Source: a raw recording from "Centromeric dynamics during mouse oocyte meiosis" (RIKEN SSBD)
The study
A collection of confocal time-lapses of mouse oocytes in meiosis, on SUMO, PIAS ligases, Sgo2 and PP2A at centromeres, and on centromeric cohesion.

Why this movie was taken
It is one of several recordings of oocytes expressing mNeonGreen-PIAS1(dn), the dominant-negative C350S form of this SUMO ligase; other oocytes in the collection express mNeonGreen-CENP-C. The file name links it to a figure panel, 2A, but the record does not say how it was used, and it was not chosen here for any particular event. Green is the PIAS1(dn) fusion; magenta is H2B-mCherry (chromosomes). Single fluorescence panel, no transmitted light. Each frame is a maximum projection of 10 planes 2.7 µm apart, so depth is lost and signals at different heights can overlap. The field is 30 µm (0.068 µm per pixel). 45 frames, about 20.1 min apart, from 0 to 882.5 min; the meiotic stage at the first frame is not recorded. Whole-field jumps are probably the microscope re-centring. Images are smoothed, gamma 0.8, with fixed contrast per channel for this movie alone, so intensities cannot be compared between movies and a weak channel may show mostly background. Bleaching is uncorrected.
Question the movie was meant to answer (inferred): where is the PIAS1(dn) fusion found over time relative to the chromosomes, and how do the chromosomes behave in an oocyte expressing it?

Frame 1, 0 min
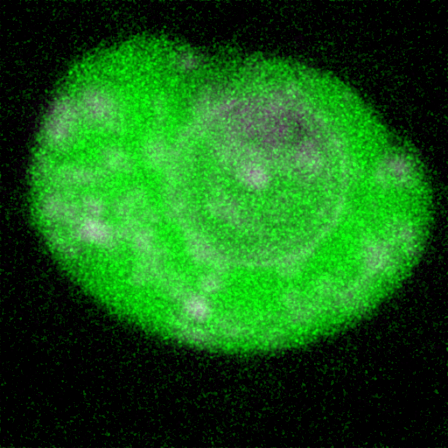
The subject is the nucleus of a mouse oocyte, the germinal vesicle, still intact in prophase I arrest. The whole glowing body is only about 27 by 21 µm, far smaller than a mouse oocyte (roughly 75-80 µm), so the dark surroundings are cytoplasm. The PIAS1(dn) fusion fills the nucleoplasm and is scarce outside, showing that it is imported and retained by a working nuclear envelope. It is weaker over a round inner body about 11-12 µm across, probably the nucleolus. H2B-mCherry forms a faint rim around this body plus scattered brighter patches, likely chromatin gathered around the nucleolus and at chromocentres; no individual bivalents are resolved. The lobed outline may reflect a folding envelope, but projection could also contribute.

In normal meiosis I, CDK1 activation breaks down the envelope, chromosomes condense into bivalents, and a spindle aligns them. Separase then cuts arm cohesin, while Sgo2-PP2A protects centromeric cohesin so that sister chromatids stay together until meiosis II. PIAS ligases promote transfer of SUMO to target proteins, and SUMO is implicated in centromere and chromosome function. The C350S form should interfere with endogenous PIAS1, so the recording asks where it goes once the nucleus opens, and whether chromosomes still condense, align and separate. One oocyte without a control cannot establish cause.

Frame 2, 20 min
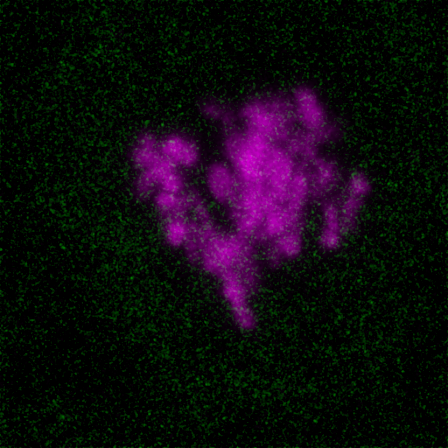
The oocyte has undergone germinal vesicle breakdown and resumed meiosis I within this 20-minute gap. The PIAS1(dn) fusion no longer fills a bounded nucleus and leaves only a faint haze, so the envelope has stopped retaining it. Spreading from this nucleus into a whole oocyte would dilute it roughly 30-fold, enough to explain the loss without degradation. No clear centromeric spots or chromosome coating emerge; weak specks over the chromatin could be noise or a small bound fraction.

The chromatin has compacted into thick H2B-mCherry-labelled rods and clumps, probably condensing bivalents as CDK1 activity rises. They occupy about 16 µm, less than the former nucleus, so they have also drawn together. The ring around the putative nucleolus is gone and a dense cluster lies near its former place, consistent with nucleolar disassembly. Chromosomes remain disordered, with outlying rods and no plate, as expected before alignment. Condensation thus proceeds despite the fusion.

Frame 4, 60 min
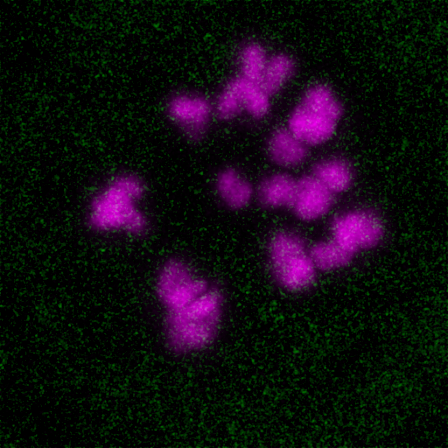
The bivalents are shortening and moving apart, as expected in early prometaphase I. The irregular rods and fused clumps have become shorter, smoother bodies, several of them free but many still touching in groups, so chromosome compaction and individualization continue, though incomplete, with the fusion present. By 40 min the chromatin has split into two unequal groups around a gap. By 60 min it has dispersed into a loose, roughly 20 µm ring with a few bodies inside, reversing the earlier gathering to about 16 µm. This is too early and too disordered to be anaphase.

In other mouse oocytes, microtubules growing after envelope breakdown form a spherical, apolar spindle, and chromosomes move along its surface before they gather into a belt [PMC12457643]. That probably explains this spread, although the spindle is unlabelled. About a dozen bodies are distinguishable, fewer than the 20 expected bivalents, so some must overlap; the cross-shaped one could be a bivalent with a chiasma or two crossing.

The PIAS1(dn) fusion remains a faint haze without convincing centromeric foci, which does not exclude a small bound pool.

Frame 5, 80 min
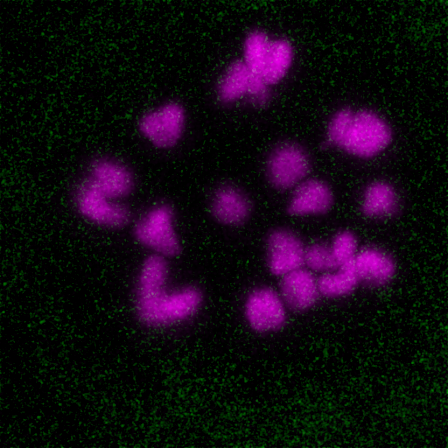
The bivalents continue to separate from one another in prometaphase I but have not begun to align. The group still spans about 20-21 µm, so outward expansion has nearly stopped while the chromosomes rearrange within that space. Clumps loosen: the cluster on one flank resolves into several short bodies, the neighbouring chain breaks up, and the opposite side opens into separate curved or angled bodies. About 16-18 bodies can now be told apart, closer to the expected 20 bivalents. The C- and L-shaped ones may be bivalents bent at chiasmata, or touching neighbours.

A peripheral ring with a few dimmer bodies inside fits chromosomes on the surface of a microtubule ball, since a projected shell would look like this, but the spindle remains unseen.

The PIAS1(dn) fusion still forms no convincing foci. Its haze looks thinner among the chromosomes than in parts of the outer cytoplasm, perhaps because the forming spindle excludes it, though the signal is close to noise.

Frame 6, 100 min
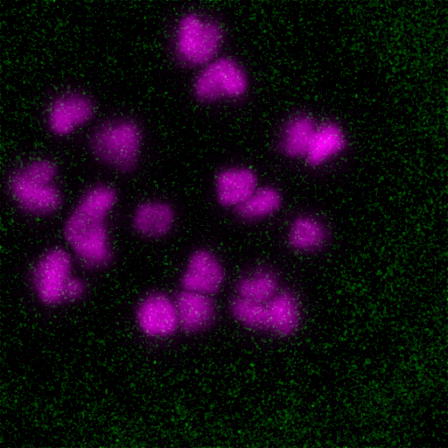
The bivalents are still in prometaphase I, held as a loosely spaced set and not yet congressing. The whole group has shifted about 4 µm, possibly through re-centring, so only movement relative to neighbours is informative. Several flank bodies and the inner pair seem to have turned together by roughly 10-15°, as if they share a scaffold, probably the unlabelled microtubule ball; a 20-minute gap leaves some identities uncertain. Individualization continues: the joined cluster at one end has parted into two bodies, and the crowded chain has reorganized into separate groups of three. About 18-20 bodies are now distinguishable, close to the 20 expected bivalents, with the spread barely wider at about 22 µm and no belt or plate.

The PIAS1(dn) fusion remains without convincing foci. Its depleted zone moved with the chromosomes while haze now lies where the set has left, strengthening the case for exclusion from the spindle region over uneven illumination.

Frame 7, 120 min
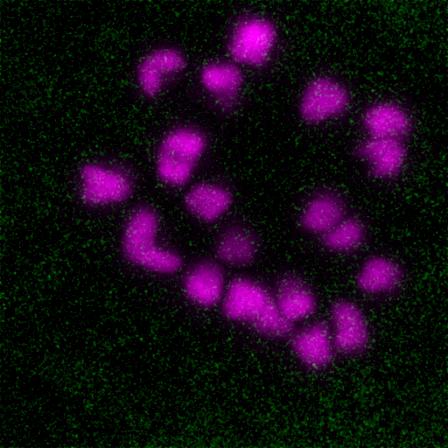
The bivalents rearrange considerably within prometaphase I but still do not align. The whole set moves about 5 µm, perhaps partly through re-centring, yet neighbours also shift relative to one another. The recognizable inner pair turns only about 10°, while the pair on the outer flank appears to swing from lying side by side along the edge to end-on, so a rigid turn of one scaffold cannot explain everything. Probably individual bivalents are sliding over the microtubule ball and changing attachments, though several identities are lost in the 20-minute gap.

The bodies crowd into an arc along one side and leave a larger clear area opposite. In other mouse oocytes chromosomes gather into a belt at roughly this stage, but with bodies still inside and a spread of 22-24 µm, this could equally be an uneven shell in projection. About 20 bodies are distinguishable, though two-lobed ones may each be one bivalent.

The PIAS1(dn) fusion still shows no convincing foci; its haze again fills the vacated cytoplasm, supporting exclusion from the spindle region.

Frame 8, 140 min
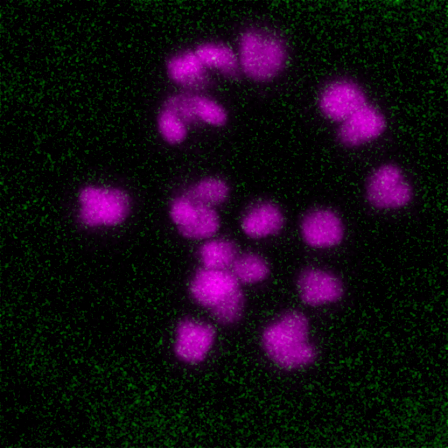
The bivalents are still rearranging in prometaphase I, and the one-sided arc of the last interval has not developed into a belt. It has broken up, and a loose column of bodies now crosses the interior while gaps open along the former arc. The apparent crowding was therefore transient, perhaps just a view of an uneven shell.

The motion is not one rigid turn or a re-centring jump: the bodies at one end and on one flank shift only about 1-1.5 µm if matched correctly, while those on the opposite side are reshuffled beyond confident tracking. Bivalents probably slide over or through the microtubule ball on unstable attachments, although projection could make surface bodies look internal. The spread stays near 22-23 µm, so there is no net gathering. Roughly 17-19 bodies are distinguishable; the drop probably reflects overlap, since several now touch.

The PIAS1(dn) fusion still shows no convincing foci, and its haze remains strongest outside the chromosome region.

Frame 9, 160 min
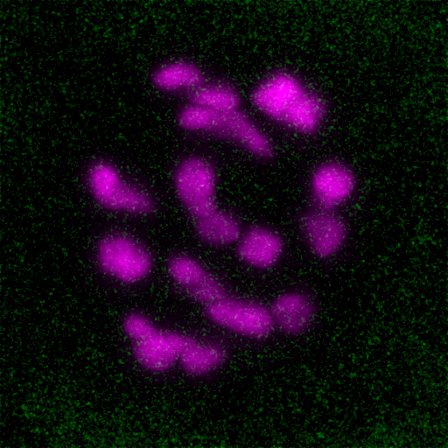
The bivalents draw closer together and several change shape, the first net gathering since the early prometaphase expansion. The set narrows from about 23 to 18 µm across while its long dimension falls only to about 21 µm. Bodies that were compact at 140 min now include elongated or tapered forms: one on a flank trails a fainter tail, about 5 µm in all, and slender bodies lie near one end and across the interior. Several share a similar long axis.

Probably microtubules are starting to pull homologous kinetochores in opposite directions as the spindle becomes bipolar, since chiasmata let a pulled bivalent stretch. Bivalents turned side-on, or overlapping end to end, would look similar, and without kinetochore or spindle labels biorientation cannot be claimed. There is no plate, and the large gap inside the set argues against completed congression. Roughly 16-19 bodies remain distinguishable, with no sign of homologue separation.

The PIAS1(dn) fusion still shows no convincing foci, including on the elongated bivalents.

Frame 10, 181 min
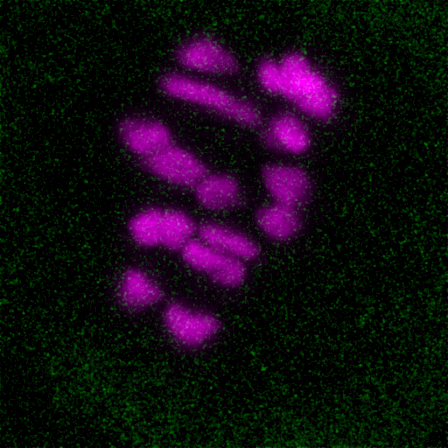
The bivalents are orienting along a shared direction and gathering across it, the best sign so far that the spindle is becoming bipolar in late prometaphase I. At least four elongated bodies now lie within about 15° of one another, including two nearly parallel neighbours. The set is about 21 µm long, roughly perpendicular to that direction, but has narrowed along it from about 17-18 to 14 µm. This is the geometry expected if kinetochores are pulled toward opposite poles while bivalents congress toward an equator, and it strengthens the stretching interpretation from 160 min.

The spindle and kinetochores remain unlabelled, so biorientation is still inferred. One slender body about 7 µm long could be a strongly stretched bivalent or two overlapping end to end. Other bodies stay rounded, triangular or clustered, so alignment is uneven and the band is far too broad for a metaphase plate. About 15-18 bodies are distinguishable, with no homologue separation.

The PIAS1(dn) fusion still shows no convincing foci on chromosomes.

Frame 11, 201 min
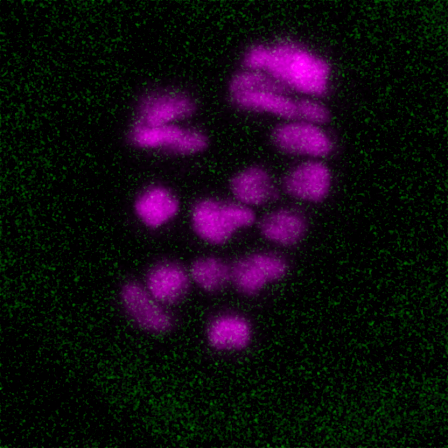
The bivalents keep reorienting in late prometaphase I, and the ordering seen at 181 min has not progressed to a plate. The set still measures about 20-21 by 14 µm, so gathering has paused. Several bodies in one half remain elongated and roughly parallel, but most in the other half now look rounded or two-lobed, and the two nearly parallel neighbours there are no longer recognizable. This weakens the earlier case for a shared bipolar axis. Probably many kinetochore attachments are still unstable, letting bivalents turn or relax, although a bivalent tipped end-on would also look round in projection.

The roughly 7 µm slender body no longer crosses the interior. It may be the 6 µm form now on one flank, or two bodies that have parted. The resulting gap is not anaphase, because bivalents still fill the middle of the other half. About 16-19 bodies are distinguishable.

The PIAS1(dn) fusion still forms no convincing foci, and its haze stays thinner around the chromosomes than outside.

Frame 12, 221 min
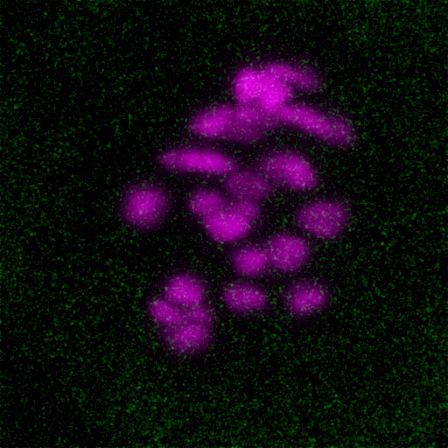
The bivalents are still rearranging in late prometaphase I, and those at one end have closed the gap left at 201 min. If matched correctly, the slender body on that flank moved about 2-3 µm inward while staying about 5 µm long, and its neighbour now nearly meets the bodies opposite. Bivalents can therefore move across the set without losing their elongation, probably under continued microtubule pulling, though projection may exaggerate the closeness.

This is not progress toward a plate: the set shortens slightly to about 20 µm but widens from 14 to about 15 µm along the suspected spindle axis. The elongated bodies in this half now fan over roughly 45-50°, perhaps following a curved or poorly focused spindle, while most elsewhere remain rounded. That further weakens the case for one settled bipolar axis. About 18-21 bodies are distinguishable, with no evidence of homologue separation.

The PIAS1(dn) fusion still forms no convincing foci.

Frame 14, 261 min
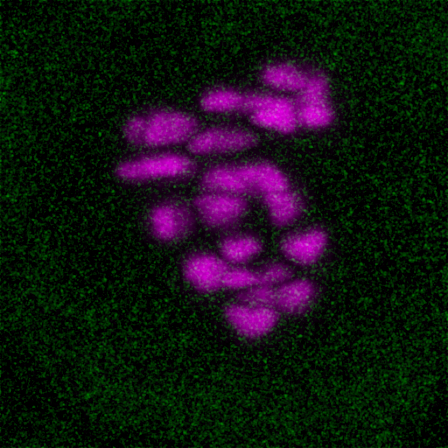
The bivalents regain a common orientation in late prometaphase I but remain far from a plate. Three neighbours on one flank, each about 4.6-5 µm long, now lie within roughly 15-20° of each other. If matched correctly, the slender one turned by about 15° and moved outward, while two blunter neighbours lengthened into line beside it. This partly restores the case for a bipolar pull, although bodies turned side-on would look similar.

The opposite end gathers in two steps: its four-body cluster breaks up into a ring around a gap, then the bodies close in, narrowing this end from about 12 to 10 µm. The set now spans about 19 by 14.5 µm, so congression is slow and local. The hook-shaped form is probably several touching bivalents. About 18-21 bodies are distinguishable, without homologue separation.

The PIAS1(dn) haze looks slightly stronger, perhaps from continued synthesis or a change in imaging depth, but forms no convincing foci.

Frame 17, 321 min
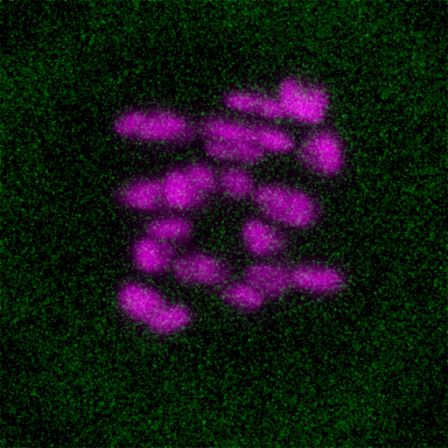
The bivalents briefly line up, then scatter along the suspected spindle axis, so late prometaphase I is still not resolving into a plate. At 281 min most elongated bodies lie in nearly parallel rows, the clearest hint yet of a common bipolar pull, and the once-narrow end is only about 9 µm wide. This end then broadens to about 12-13 µm at 301 min and 15 µm by 321 min, as bodies shift toward either side and a gap opens between them. The local gathering I called congression at 261 min was therefore temporary.

This is unlikely to be anaphase: about 19-22 bodies remain distinguishable rather than some 40 separated homologues, and several still bridge the middle in the other half. Probably unbalanced or unstable attachments let whole bivalents slide poleward, perhaps as the spindle elongates, although a turn of the set could also broaden its projection.

The PIAS1(dn) fusion still forms no convincing chromosomal foci.

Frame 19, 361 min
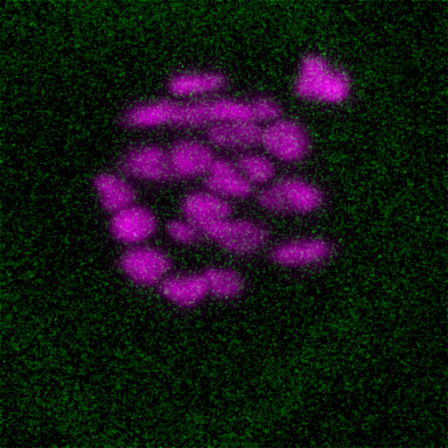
The bivalents partly reverse their scatter but still form no plate, so prometaphase I persists about 6 h after envelope breakdown. In other mouse oocytes, bivalents take about 4 h to congress [PMC6680117]. This looks slow, but the behaviour of one oocyte cannot implicate the fusion.

By 341 min, bodies at the once-split end have moved inward, leaving one slender bivalent at the flank, and by 361 min others fill the central gap. This argues against anaphase, as do the roughly 20-22 bodies still distinguishable.

The bright triangular body, possibly two overlapping bivalents, goes the other way. It loses contact with its slender neighbour after 341 min, their centres ending about 8 µm apart, mostly through the neighbour's movement if matched correctly. It now lies alone beyond the set, perhaps near a pole on a one-sided attachment, while bodies nearby keep parallel long axes. Movement in both directions suggests attachments are still being corrected.

The PIAS1(dn) fusion forms no convincing foci, even on the isolated body.

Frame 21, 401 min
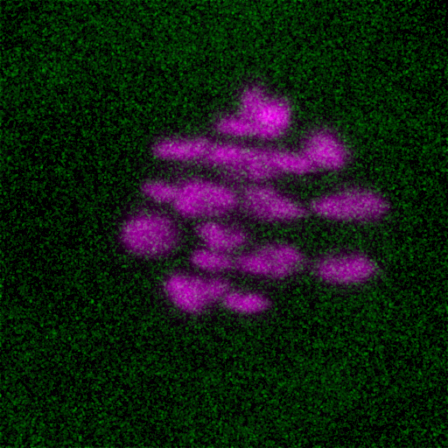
The bivalents recover their outlier and line up more strongly along one direction, but late prometaphase I still yields no plate. By 381 min the isolated triangular body, recognizable by its pointed arm, is back beside its slender neighbour, their centres falling from about 8 to 3 µm apart, and they overlap by 401 min. This return along the suspected spindle axis suggests a reversible attachment error, although the kinetochores are unseen.

Elsewhere, bodies that were rounded or oval lengthen, and by 401 min most of the elongated ones, about 4-5 µm, lie within roughly 20° of each other in stacked rows. This strengthens the case for a bipolar pull. Yet the set widens from about 16 to 18 µm along that axis as bodies on one flank move outward, so tension or stretch is not producing congression. The middle stays filled and some 17-20 bodies remain distinguishable, arguing against anaphase.

The PIAS1(dn) fusion still forms no convincing foci.

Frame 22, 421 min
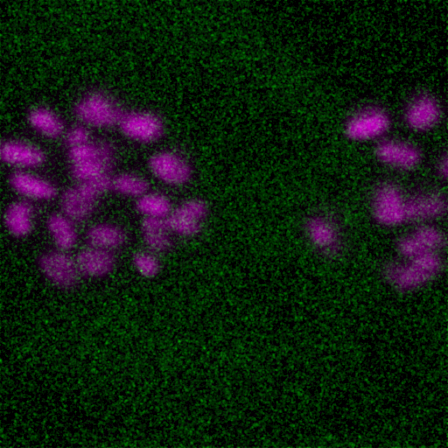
The oocyte has entered anaphase I. Since 401 min the single chromosome set has become two groups, with main masses about 9 µm apart. One holds about 18-20 bodies, near the 20 dyads expected at each pole, while at least 9-10 are visible in the other, which the field cuts off. Together they exceed 20 bivalents, so homologues have parted rather than bivalents merely scattering. Bodies shrink from about 4-5 to 2.5-3 µm, as expected when each bivalent splits.

Probably APC/C activity released separase, which cut arm cohesin. The groups parted along the elongated bodies' axis, confirming that this was the spindle axis. The count fits sisters staying paired, although sister centromeres are unresolved. One body trails the truncated group by about 3-4 µm, perhaps a laggard.

Anaphase began without a tight plate in any recorded frame, although one could have formed briefly within the gap. At about 6.5-7 h after envelope breakdown, it is not obviously late, despite the slow alignment noted earlier. The PIAS1(dn) fusion still shows no convincing foci.

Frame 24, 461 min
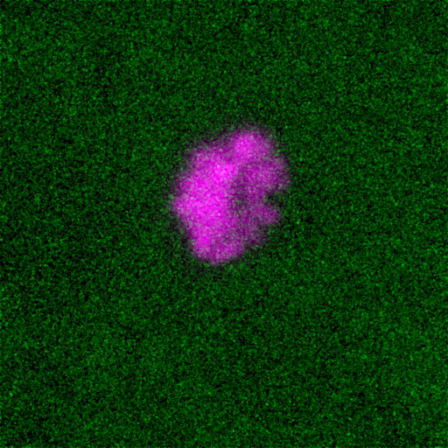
The oocyte completes chromosome segregation and reaches telophase I: the dyads of one group have packed into a single mass by 441 min. A group about 14 µm across is now roughly 7 by 9 µm, and its crowded H2B-mCherry makes it look brighter. In other mouse oocytes, chromosomes are most tightly gathered in the interval between the two divisions, before they individualize again on the second spindle [PMC6680117]. The mass is a dense crescent with a dimmer arc closing it, perhaps dyads ringed around a spindle seen obliquely. By 461 min its edge is more lobed, possibly early loosening.

The sister group is not visible, probably because re-centring left it outside the field or depth. The mass carries only about half of the H2B-mCherry signal of the set before anaphase, as one group of dyads should, so the groups have very probably not rejoined. PIAS1(dn) haze extends on all sides without a visible cell border, so this is probably the set kept by the oocyte, though polar body extrusion is unseen. No laggard remains in view.

The fusion brightens diffusely, perhaps from synthesis or imaging depth, but is slightly weaker over the chromatin than around it and forms no foci there, arguing against a re-formed, importing nucleus.

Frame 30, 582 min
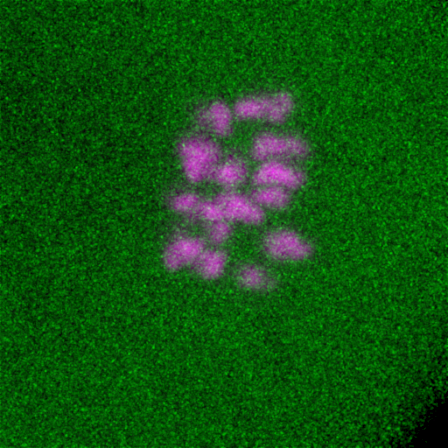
The oocyte has passed directly into meiosis II and is now in prometaphase II. The telophase mass stays compact through 481 min, then loosens abruptly by 501 min into separate bodies spread over about 10 by 12 µm. By 521 min they form a U-shaped chain with one outlier, which can no longer be singled out from a 12 µm ring at 542 min. This resembles the earlier prometaphase I spread and is probably driven by the unlabelled second spindle assembling.

By 582 min many bodies, 2-3 µm long, share a long axis, and the set narrows to about 10 µm along it, suggesting an emerging bipolar axis but no plate. About 16-18 are distinguishable, compatible with 20 overlapping dyads and not with wholesale sister separation.

H2B-mCherry at the field edge at 521 min, beside the cytoplasm's border, may be polar body chromatin, which would favour this being the retained set. The PIAS1(dn) fusion continues to brighten diffusely, with no nuclear accumulation or convincing foci.

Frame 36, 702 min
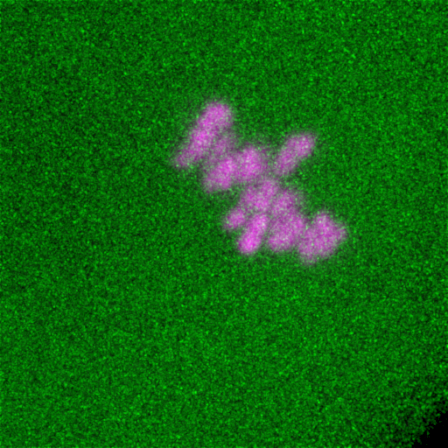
The dyads congress into a rough equatorial band as the oocyte moves from prometaphase II toward metaphase II. Gathering is not steady: the set stays about 9-10 µm across through 622 min, then tightens by 662 min, with most dyads now in a diagonal band about 7 µm wide and 13-14 µm long. The band turns by roughly 40°, mostly between 622 and 662 min, and the dyads' long axes turn with it, staying roughly perpendicular to it. That shared turn suggests the whole unlabelled second spindle rotated, and supports a bipolar pull on sister kinetochores.

Alignment remains imperfect. A body off one flank at 642 min is no longer separate by 662 min, probably having congressed, while one on the opposite flank, perhaps the same dyad since 622 min, still stands apart. A gap across the band at 682 min closes by 702 min, so it was not anaphase. Only about 11-14 bodies are distinguishable, because they overlap; nothing indicates sister separation.

The PIAS1(dn) fusion remains diffuse, without convincing foci.

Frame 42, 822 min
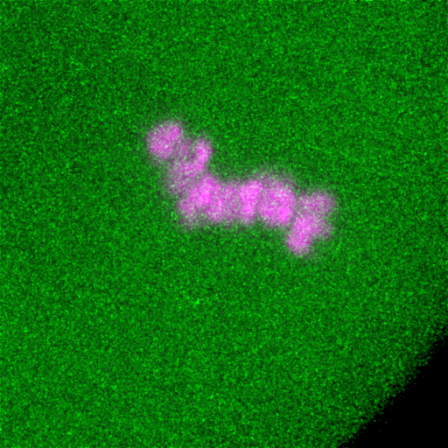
Most dyads draw into a tighter plate, so the oocyte approaches metaphase II, but congression is incomplete because one end stays out of line. Progress is not steady. At 742 min the band opens a gap and one small body stands about 2 µm off one flank, but by 762 min no isolated body remains there, so it has probably been pulled back. That body carries only about 2-3% of the set's H2B-mCherry, which fits a small dyad or a single chromatid. The band is still about 6 µm thick at 782 min, then narrows along its middle to about 4.5 µm by 802 min and 4 µm by 822 min. Opposing pulls on sister kinetochores probably strengthened as attachments stabilized.

The band turns by about 25-30° between 762 and 782 min, and the dyads' long axes turn with it, again suggesting rotation of the whole unlabelled spindle. One end still bends away from the plate; its outermost dyad stood free at 802 min and nearly touches its neighbours at 822 min.

There is no wholesale sister separation, but dyads overlap too much in the band to show whether every sister pair is still joined, so cohesin protection is not tested here. The PIAS1(dn) fusion stays diffuse, without convincing foci.

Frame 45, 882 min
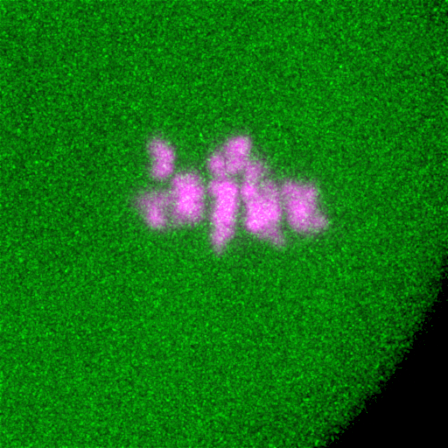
The dyads lose the tighter plate of 822 min, so this oocyte ends the recording without stable alignment, more than 6 h after its dyads became individual again. In other mouse oocytes, congression in meiosis II takes about 70 min [PMC6680117]. A gap splits the band at 842 min, with one half about 5 µm thick. By 862 min the halves have rejoined and the band is straighter, though one dyad hangs off an end. By 882 min the set breaks into short columns and widens to nearly 8 µm at its middle, with one dyad and a small cluster displaced toward the same flank.

Probably kinetochore attachments remain unstable and some dyads slide poleward. The band also turns by about 10-15°, so a tilted plate could look broader, but the dyads still lie roughly across it, suggesting the unlabelled spindle turned with them.

This is not anaphase II: there is one set, with about 11-14 bodies distinguishable and no clear doubling. The slender 4.7 µm body could be a stretched dyad or two overlapping. Unfertilized mouse oocytes normally arrest at metaphase II. The PIAS1(dn) fusion remains diffuse, without convincing foci.

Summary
The oocyte leaves prophase arrest and completes meiosis I. At 0 min an intact germinal vesicle retains PIAS1(dn); by 20 min the envelope has broken down, the fusion has dispersed and chromosomes are condensing. Bivalents separate into a loose shell by 60-120 min, probably around the unlabelled microtubule ball. From 160 to 401 min they elongate, line up and scatter again, probably because microtubule attachments form and fail, without a tight plate in any recorded frame. By 421 min homologues have parted, implying cleavage of arm cohesin by separase. The visible group of about 18-20 bodies fits dyads whose sisters stay paired.

One group compacts by 441 min, with about half of the earlier H2B-mCherry signal, loosens by 501 min and enters prometaphase II without visible nuclear re-formation. Its dyads gather into a band by 662-702 min and a tighter but still bent plate by 822 min, but the band splits at 842 min, rejoins, and is disordered again at 882 min. No anaphase II is seen.

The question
The movie answers this partly. PIAS1(dn) is nucleoplasmic at 0 min, then diffuse from 20 min onward, without convincing centromeric foci or chromosome enrichment in any frame, whereas centromeric spots are obvious in a CENP-C oocyte of the same collection. During meiosis I the haze is thinner in a rounded zone around the chromosomes, probably the spindle. The faint haze could hide a small bound pool early on; later, bright cytoplasm projected over chromatin could hide one.

Chromosome behaviour is clearer: condensation (20-60 min), prolonged rearrangement (160-401 min), homologue separation (421 min), and unstable alignment in meiosis II (702-882 min). Wholesale loss of sister cohesion is not seen, but sister centromeres are unresolved and dyads overlap, so separation of a few sisters cannot be excluded. Oocytes filmed alongside vary. Two others with the fusion, and one with CENP-C, gathered to about 10 µm along the apparent spindle axis before anaphase I, against about 18 µm here at 401 min, so the scatter is not a constant effect of the fusion. Their meiosis II bands were also 7-10 µm broad, no tighter than this one. The movie cannot show whether PIAS1(dn) blocks SUMO transfer or causes poor alignment.

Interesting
1. Anaphase I follows widely scattered bivalents at 401 min. The oocyte checkpoint responds only weakly to a few misaligned chromosomes [PMC3898714], or a brief plate formed between frames. Separation is well supported; anaphase without a plate is uncertain. Imaging every 2-3 minutes with kinetochore, Mad2 and securin reporters, in fusion-expressing and control oocytes, would test this.

2. The meiosis II plate tightens by 822 min, then loses order, more than 6 h after the dyads individualized; congression there normally takes about 70 min [PMC6680117]. Attachments may be unstable, a few sisters may have come apart, or a tilting spindle may broaden the projection; I am moderately confident that alignment is truly lost, because dyads become displaced. Three-dimensional tracking with tubulin and kinetochore labels, plus cold-stable microtubule assays, would distinguish these.

3. PIAS1(dn) haze brightens from about 240 min, before anaphase I, and keeps rising to the end. Two other oocytes with the fusion also brighten, so a chance change of imaging depth in this oocyte is an unlikely sole cause; continued synthesis or slower degradation could explain it. The rise is clear, its cause is not. Depth-corrected whole-oocyte measurements, a translation block and a co-injected inert fluorescent protein would help, as would asking whether alignment defects scale with fusion level.

